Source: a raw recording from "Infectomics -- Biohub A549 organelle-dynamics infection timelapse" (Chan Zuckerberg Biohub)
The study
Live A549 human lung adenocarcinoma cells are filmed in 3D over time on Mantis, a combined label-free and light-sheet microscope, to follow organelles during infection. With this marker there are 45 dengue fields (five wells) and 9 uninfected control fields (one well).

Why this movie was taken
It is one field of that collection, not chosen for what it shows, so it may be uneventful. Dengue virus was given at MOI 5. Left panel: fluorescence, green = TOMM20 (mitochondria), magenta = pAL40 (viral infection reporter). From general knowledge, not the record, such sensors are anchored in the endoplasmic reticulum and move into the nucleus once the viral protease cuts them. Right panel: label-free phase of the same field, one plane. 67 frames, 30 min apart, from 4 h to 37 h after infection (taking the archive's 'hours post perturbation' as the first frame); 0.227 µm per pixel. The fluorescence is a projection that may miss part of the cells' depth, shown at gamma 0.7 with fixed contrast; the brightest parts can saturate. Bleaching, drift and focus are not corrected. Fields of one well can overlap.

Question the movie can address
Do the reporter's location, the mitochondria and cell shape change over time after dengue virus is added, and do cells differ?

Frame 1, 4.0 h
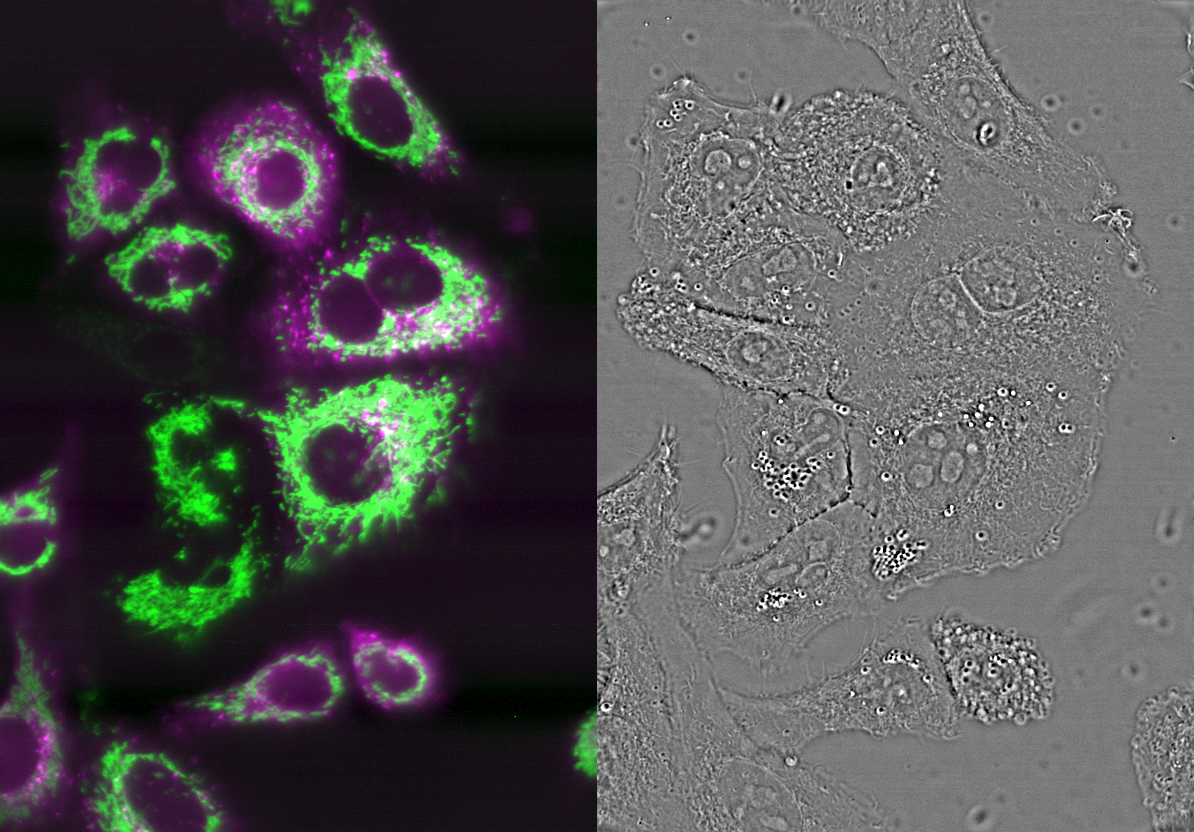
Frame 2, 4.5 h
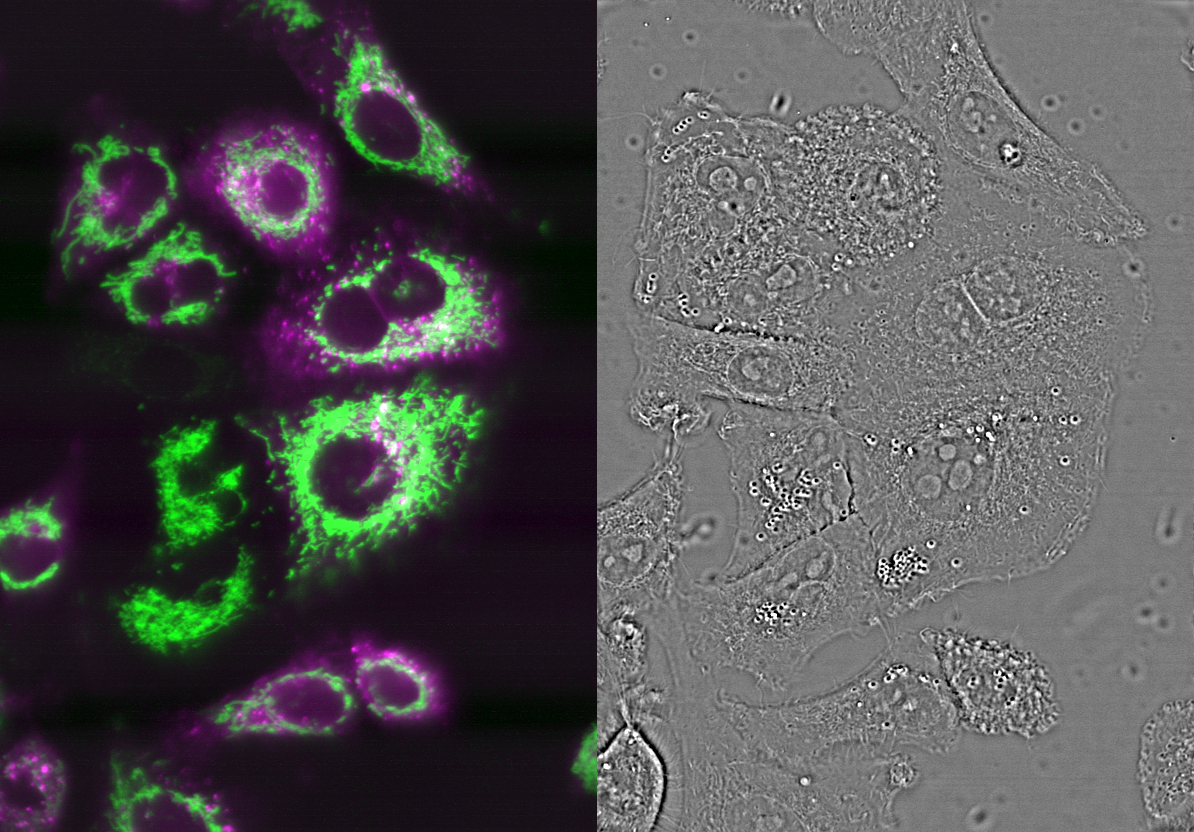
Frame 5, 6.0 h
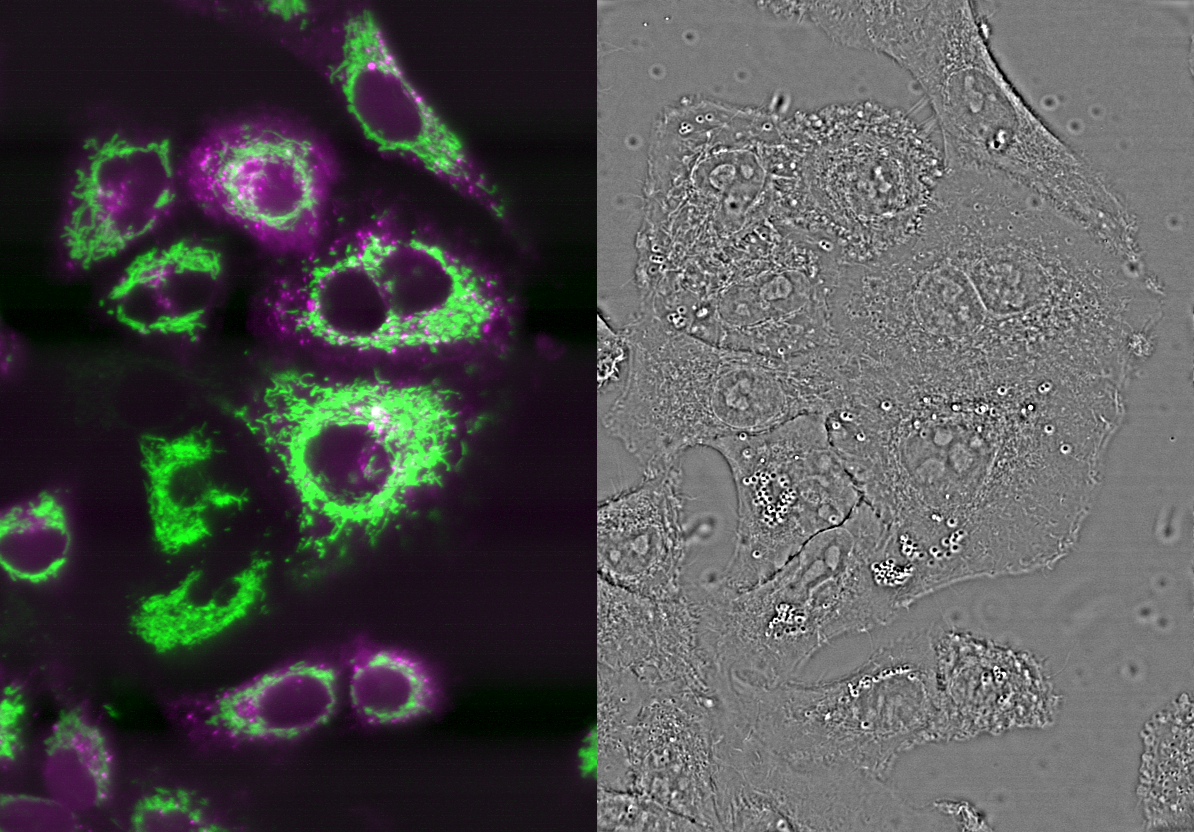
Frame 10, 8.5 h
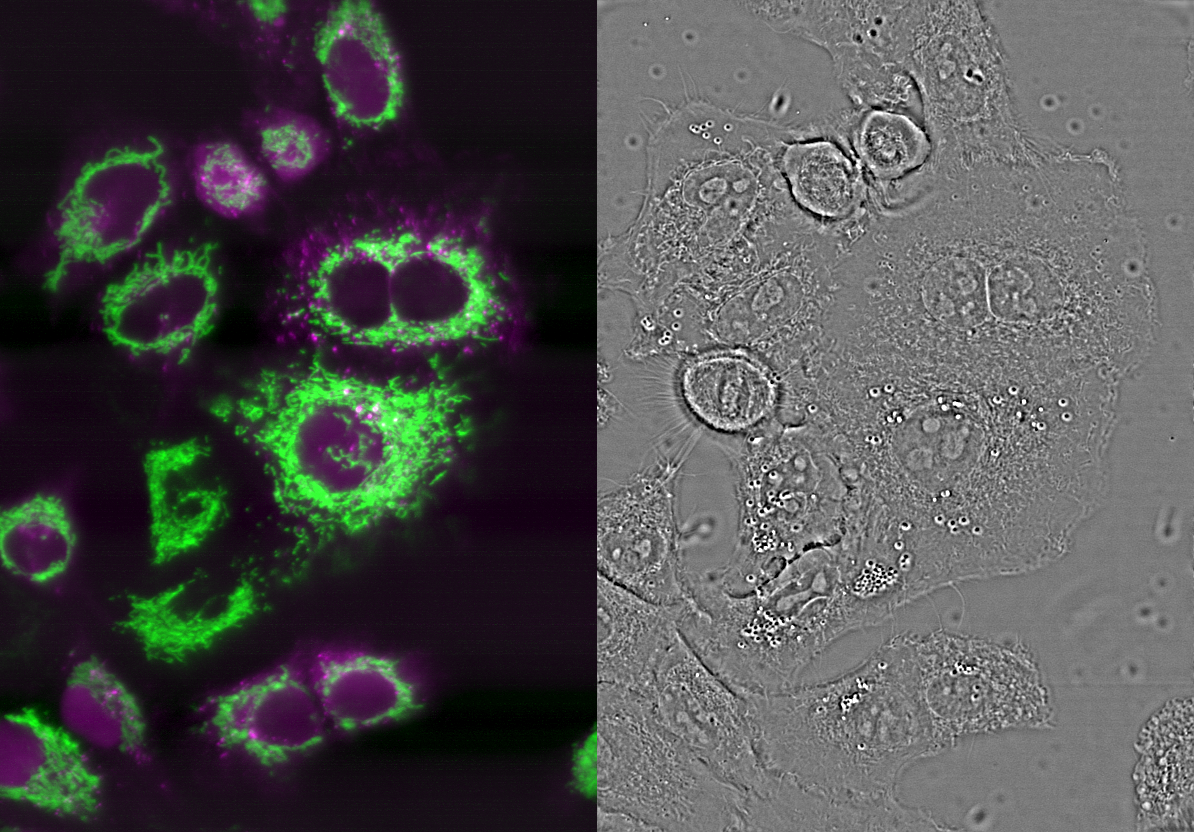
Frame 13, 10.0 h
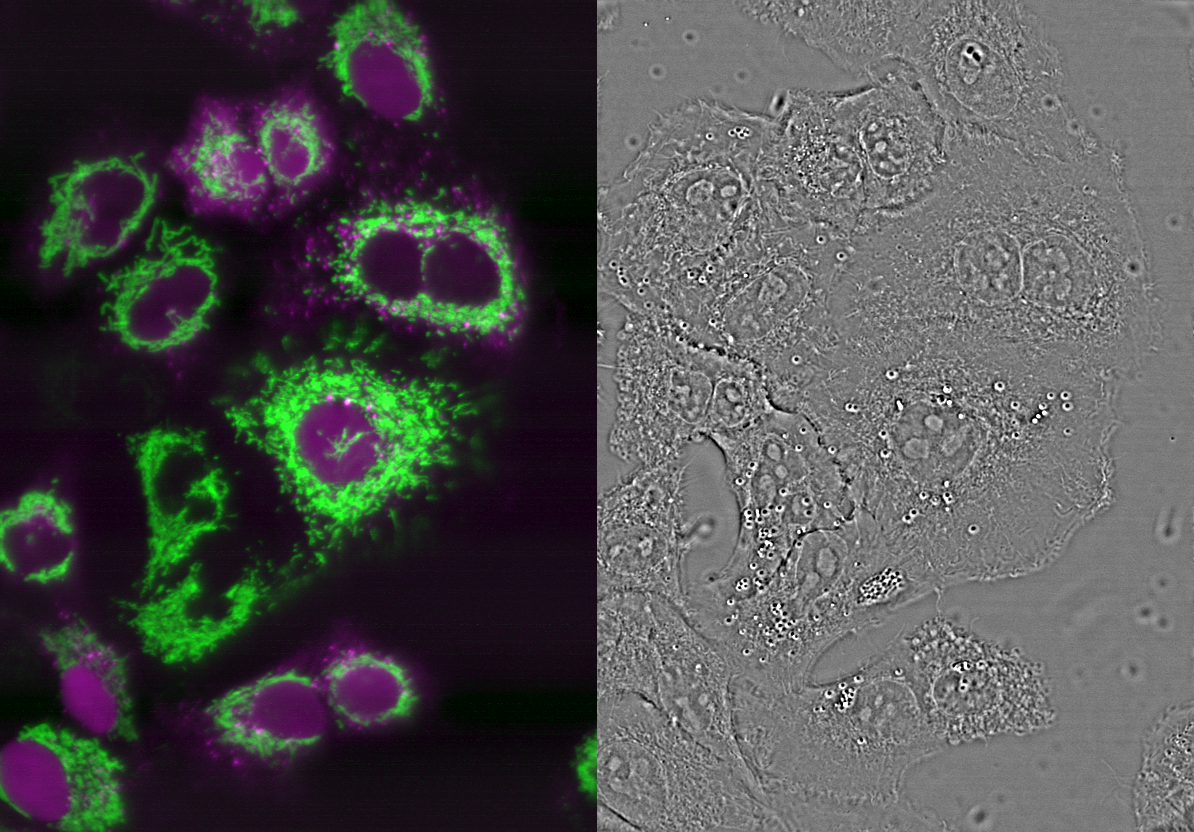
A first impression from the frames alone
Refractile droplets disappear from the central region after the reporter turns nuclear. In the frames, small round refractile bodies lie scattered around the central nucleus and in tight clusters at the neighbouring cell borders from 4 h to about 15-17 h. They thin out through 17-19 h and are almost gone around the central nucleus by 20.5-21.5 h. The notes mention them only at the start. If they are lipid droplets, the loss fits earlier work in which dengue triggers lipophagy and consumes lipid droplets, and here it would follow the nuclear reporter rise by several hours. Droplets in the reporter-poor cells also fade, which could mean hidden infection, starvation or an optical cause. Droplet identity and the viral link are inference.

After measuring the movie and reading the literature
Droplets vanish hours after dengue sensor turns nuclear
In one large lung cell given dengue virus, small round droplets that look like stored fat stayed for about eight hours after the infection sensor entered the nucleus, then disappeared between about 17 and 22 hours; a second infected cell did something similar, but whether the virus causes this was not tested.

The cause is untested: no lipid dye, lysosome marker, inhibitor or full phase stack exists here, controls come from one well, and droplets were not aligned to reporter onset in an unselected set of cells.

What is seen is clear. The large central cell begins with refractile rings scattered around its nucleus and a cluster at its edge. Detected rings number 10-18 from 4 to 17 h, 2-5 at 20-21.5 h and none at 22.5 h. The fall begins later than the first reader wrote, and the cluster outlasts 21.5 h. Rim contrast drops before loss; ring radius does not clearly change. The cell does not divide, but it collapses by 30 h, so the absence is established for about 7 h only.

The reporter reaches half its nuclear rise at 9-9.5 h, near the timing published for a similar sensor. Loss therefore begins about 8 h later. In well A4, one cell has a bright nuclear reporter by 11.5 h and loses its droplets by about 17.5 h. Both cells were picked because they fade; two selected cells are not a rate.

Across fields, counts at 20.5-29 h fall to 0.28, 0.40 and 0.29 of early values in 3 of 3 dengue movies, against 0.62, 1.37 and 0.69 in three uninfected fields. Against a viral cause, 2 of 3 controls decline, and one dengue field recovers to 0.54 late, near the controls. Surviving droplets avoid reporter-positive nuclei in only 1 of 3 dengue fields. Some reporter-positive cells keep or gain large refractile bodies. Reporter-poor neighbours also lose droplets, but they divide, one seems to die and one keeps a cluster to the end, so they do not show hidden infection.

Data handling could contribute. The phase panel is one plane, with clipped grey levels, so axial movement could mimic loss; dust and nucleoli staying sharp argue against a stage focus shift, not against droplets moving within the cell. The fluorescence projection affects reporter intensity more than the droplet counts. Fixed boxes, undercounted clusters, crowding and death affect counts.

Infection-linked lipid droplet loss remains the best reading at about even odds. Its closest opened precedent is dengue lipophagy, with decreases in Huh-7.5, HeLa and HEp-G2 but an increase in BHK. What may be new is A549 and the delay, in one measured cell.

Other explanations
1. Depletion with time in culture, independent of infection (about 20%). For: 2 of 3 control fields decline and reporter-poor neighbours lose droplets. Against: no control reaches 0.28-0.40 at 20.5-29 h; one rises; droplets in a followed control area keep their ring profile to 37 h.
2. Droplets leave the single phase plane as the cell changes shape (about 15%). For: one plane only; contrast falls while radius does not. Against: dust, nucleoli and lamella stay sharp, and droplets in the lamella fade too; no return in the 7 h before the cell collapses.
3. General decline of a dying cell (about 10%). For: the central cell collapses by 30 h, about 7 h after loss. Against: it stays spread with sharp nucleoli until 29 h. This may itself be due to infection.
4. The bodies are endosomes, lysosomes or vacuoles (about 5%). Not tested; clustered high-contrast rings are typical of lipid droplets (general knowledge).
5. Division: excluded for the central cell, real for neighbours and field counts. Crowding and death also alter field counts.
Light damage: controls carry the same markers and presumably the same exposure, yet keep droplets.

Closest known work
Nearest opened: PMC3185800 (passages), review by Heaton and Randall: dengue-induced autophagosomes colocalise with lipid droplets, and droplet volume and triglyceride fall. Same: direction. Differs: no single-cell live timing in the passages read, not A549.
PMC11051834 (opened, passages): review table lists dengue droplet decrease in Huh-7.5, HeLa and HEp-G2, increase in BHK and leukocytes/macrophages. A549 is not listed for dengue.
PMC2760139 (opened, passages): opposite result, 3-fold more droplets in dengue-infected BHK cells at 48 h, fixed.
PMC9640912 (opened, passages): live dengue protease reporter, nuclear entry from about 8 h, close to the 9 h here; droplets only proposed as a future marker.
PMC12621716 (opened, abstract-length record only): cholesteryl-ester droplets needed by dengue and Zika.
PMC9667116 (not opened, search abstract): Zika lowers droplet size and triglyceride in Huh7.
PMC11166935 (not opened, calls ran out; search abstract): label-free holotomography of droplets in SARS-CoV-2 infected cells.
Left as new: A549 and the protease-to-loss delay in one live cell, with a second cell less well timed.

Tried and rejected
Single-threshold template counts: same direction but a high false-hit floor, replaced by the closed-ring test. Shrinkage by ring radius: no clear trend. Late droplets against reporter-positive nuclei: supports a link in 1 of 3 dengue fields. Numeric reporter onset for the A4 cell: a window peak does not separate cytoplasm from nucleus, so its timing is by eye. A third dust patch had correlation 0.44-0.69; its contrast is low (SD about 2) and I judged it noise-limited, but it does not itself confirm stable focus. My earlier statement that droplets stayed absent to 37 h is withdrawn, since the cell collapses by 30 h.

